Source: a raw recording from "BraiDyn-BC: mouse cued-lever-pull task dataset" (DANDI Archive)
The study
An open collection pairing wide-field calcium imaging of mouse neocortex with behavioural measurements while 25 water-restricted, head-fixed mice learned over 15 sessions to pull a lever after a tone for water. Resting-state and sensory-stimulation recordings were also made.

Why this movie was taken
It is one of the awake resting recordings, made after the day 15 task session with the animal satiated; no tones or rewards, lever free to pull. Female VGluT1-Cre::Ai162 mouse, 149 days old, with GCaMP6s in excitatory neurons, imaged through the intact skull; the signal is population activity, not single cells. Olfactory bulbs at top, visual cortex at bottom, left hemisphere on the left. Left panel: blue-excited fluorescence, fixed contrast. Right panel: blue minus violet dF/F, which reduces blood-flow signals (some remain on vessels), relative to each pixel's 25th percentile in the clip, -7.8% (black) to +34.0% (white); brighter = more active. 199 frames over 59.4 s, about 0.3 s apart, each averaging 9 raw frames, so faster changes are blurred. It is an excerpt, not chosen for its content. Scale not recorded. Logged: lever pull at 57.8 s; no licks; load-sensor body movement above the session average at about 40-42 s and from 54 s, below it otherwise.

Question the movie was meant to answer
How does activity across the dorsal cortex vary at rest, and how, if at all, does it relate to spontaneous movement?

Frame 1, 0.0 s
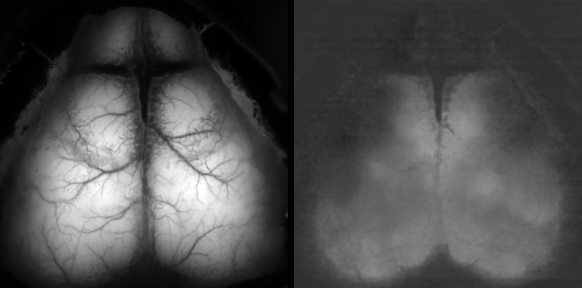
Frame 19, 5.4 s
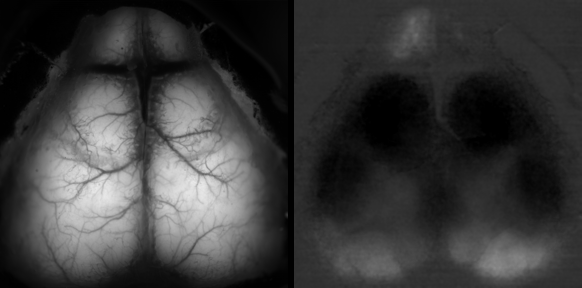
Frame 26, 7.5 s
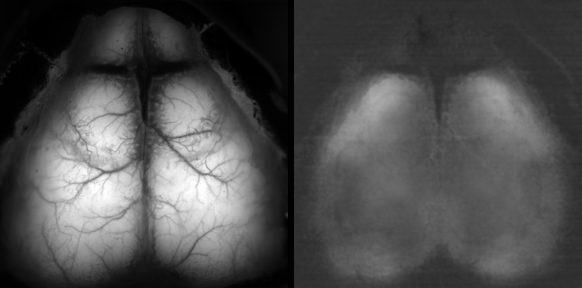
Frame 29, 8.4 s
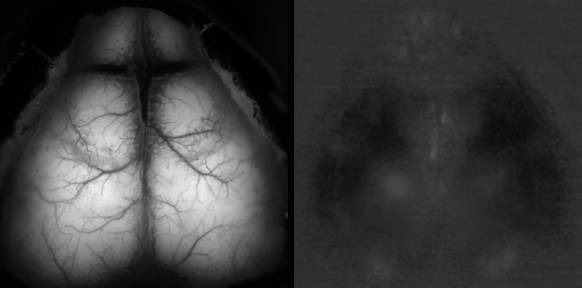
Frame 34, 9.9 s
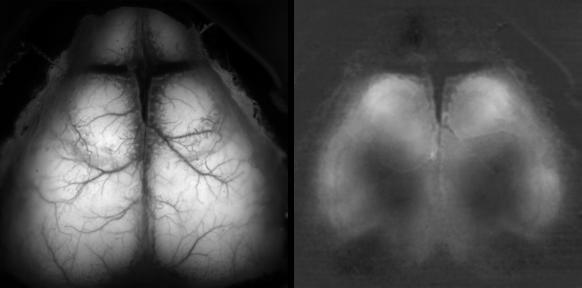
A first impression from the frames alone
The movement map appears in weaker form when body movement is below average. Seen: at 4.8 s the cortex shows nearly the same geometry as at 40.5-42.3 s and 55.8-57.6 s. Parietal wedges are bright on both sides, lateral islands and frontal lobes are dim, visual cortex is bright with right bias, and the left bulb is lit. Partial copies appear at 15.0 s and 29.1-30.0 s, all with logged movement below average. Inference: parietal drive may not simply be feedback from body movement. One internal state (arousal, sniffing or postural tone) could produce the whole map, with gross movement only raising its gain. The alternative is twitches too small or brief for the 2 s load average.

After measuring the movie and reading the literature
Faint movement-like brain pattern during apparent stillness
In one resting mouse's one-minute clip, the cortex four times briefly resembled its own movement pattern while it seemed still, but only the clearest of the four beat chance, and small unseen fidgets could explain it.

The test that would decide the cause could not be run. Full-rate load, face video, pupil and respiration are not in these files, so what follows is a pattern with an untested mechanism.

Does this mouse's cortex enter its movement state while apparently still? Four multi-frame events in the quiet part of one clip resemble the map from its 2 movement bouts: parietal wedges and visual cortex bright, frontal lobes dim, left olfactory bulb lit. The resemblance survives removal of global signal, use of either bout alone as template, and use of blue light without violet subtraction. Peak strengths are about 40-60% of movement.

Chance explains more than the first reader supposed. The map lies near the main axis of resting activity (|r|=0.83). In timing-scrambled surrogates, map-like frames are as common as in the data (16.5% against 15.1%, p=0.32). Only the best match, at 4.5 s, stands out (p=0.014; posterior cortex alone p=0.05). So 1 of 4 events is individually convincing.

The copies are also distorted. At 4.5-4.8 s frontal dimming is full size and parietal brightening about a third; at 5.1-5.4 s parietal brightening is gone; at frames 47-48 bright pixels reach 0.58 of movement while dim pixels barely change. One map with variable gain does not describe this.

Below-average load is not stillness, because the average is raised by large movements. Over 19 quiet two-second bins, map strength follows load (rho=0.65; phase-randomised p=0.006). Strength exceeds 0.5 in 4 of 6 bins with load at or above 0.5 and 2 of 13 below. Against this, one event (14.1-15.0 s) lies wholly in a 0.4 bin, two higher-load bins lack a strong copy, frontal dimming does not follow load, and in two other resting mice the coupling is reversed or weak, with faint look-alikes at load 0.3. Small fidgets are a sufficient explanation, not a shown one; ordinary resting alternation is close behind.

A 0.1 px whole-image step follows the map. Its predicted effect is too small and differently patterned. I infer brightness-driven registration and did not count it as movement.

The source paper does not report this in the passages read. The nearest study opened, PMC10592480, already describes posterior activation at movement onset, frontal rest fluctuations and broad twitch responses. What is left is the unequal frontal and parietal make-up and left-bulb participation, in one mouse.

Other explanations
1. Ordinary resting front-back alternation that resembles the map: about 35%. For: surrogate frame counts match (p=0.32); |r|=0.83 with still PC1; frames 18-19 and 108-110 are mainly frontal dimming plus visual brightness. Against: the best match exceeds surrogates (p=0.014, posterior p=0.05; 1 of 4 events), and strength follows load in this movie.
2. One internal state makes the whole map and movement only raises its gain: about 12%. For: left bulb joins in; faint look-alikes at load 0.3 in 2 of 2 other resting mice. Against: dim and bright parts do not scale together in the copies (dim 0.07-1.65, bright 0.06-0.58 of movement). Pupil and respiration were not available.
3. Optical or processing artefact: under 5%. Blue-only signal shows it too; predicted effect of the 0.1 px step is sd 0.63%, r=-0.22 with the map. Against dismissal: the step follows the map closely (r=-0.85) and I could not view violet alone.
4. Movement preparation without output: under 5%, untested; no gross movement was logged soon after the first four events.

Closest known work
Nearest, PMC10592480 (opened, passages): wide-field calcium imaging of awake mice on a wheel. Same: visual activation at locomotion onset, frontal fluctuations at rest that fall in locomotion and decouple from posterior cortex, small startle or twitch events activating broader sensory regions; it says the rest fluctuations match no discernible sensory input or motor output. Differs: locomotion and 10 s correlation states; no movement map projected on stillness, and no bulb signal, in passages read. Left as new: only the within-mouse projection, the unequal frontal and parietal parts and the left-bulb participation, in one mouse.
PMC11209646 (opened, passages): wide-field voltage, pupil and orofacial movement; coupling mainly in movement, the weak rest residue near medial somatosensory and posterior parietal cortex.
PMC13326863 (opened, passages): whisking bouts occur with subtle whole-body twitches and pupil dilation; two-photon, auditory cortex.
PMC9512619 (opened, passages): fidgets broadcast across visual areas; two-photon.
PMC11136495 (opened, passages): widespread ensembles tied to spontaneous movement or arousal; single cells.
PMC10238096 (search abstract only): cholinergic and noradrenergic axons track movement and arousal.
PMC6768091 (Musall 2019): not openable, background only.

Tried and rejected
Image displacement as an independent movement detector: it follows the map (still r=-0.85) but is a near-quantised vertical step (-0.1 / +0.01 px, x sd 0.003-0.006 px) shared by skull and brain. I infer rigid registration pulled by cortical brightness; a real tiny head shift is not excluded. Frame-difference and speed proxies miss the known movement bouts, so their silence is uninformative. Extrapolating the quiet load slope overshoots.
Could processing make it? Violet subtraction: no, blue-only agrees. Baseline: the 25th percentile of this excerpt sets each pixel's zero, but I subtract the still-frame mean; a median baseline in blue-only gives the same. Averaging 9 raw frames blurs events under 0.3 s but the events last several frames; it could hide brief twitches or merge sequential frontal and parietal events into one map. Excerpt: one minute, 2 movement bouts, may be unrepresentative. Widefield projection mixes depths and cannot assign cells. No repeated frames. Saturated pixels, 1,931 of 45,581 in the mask, were excluded in a check and do not change the result.

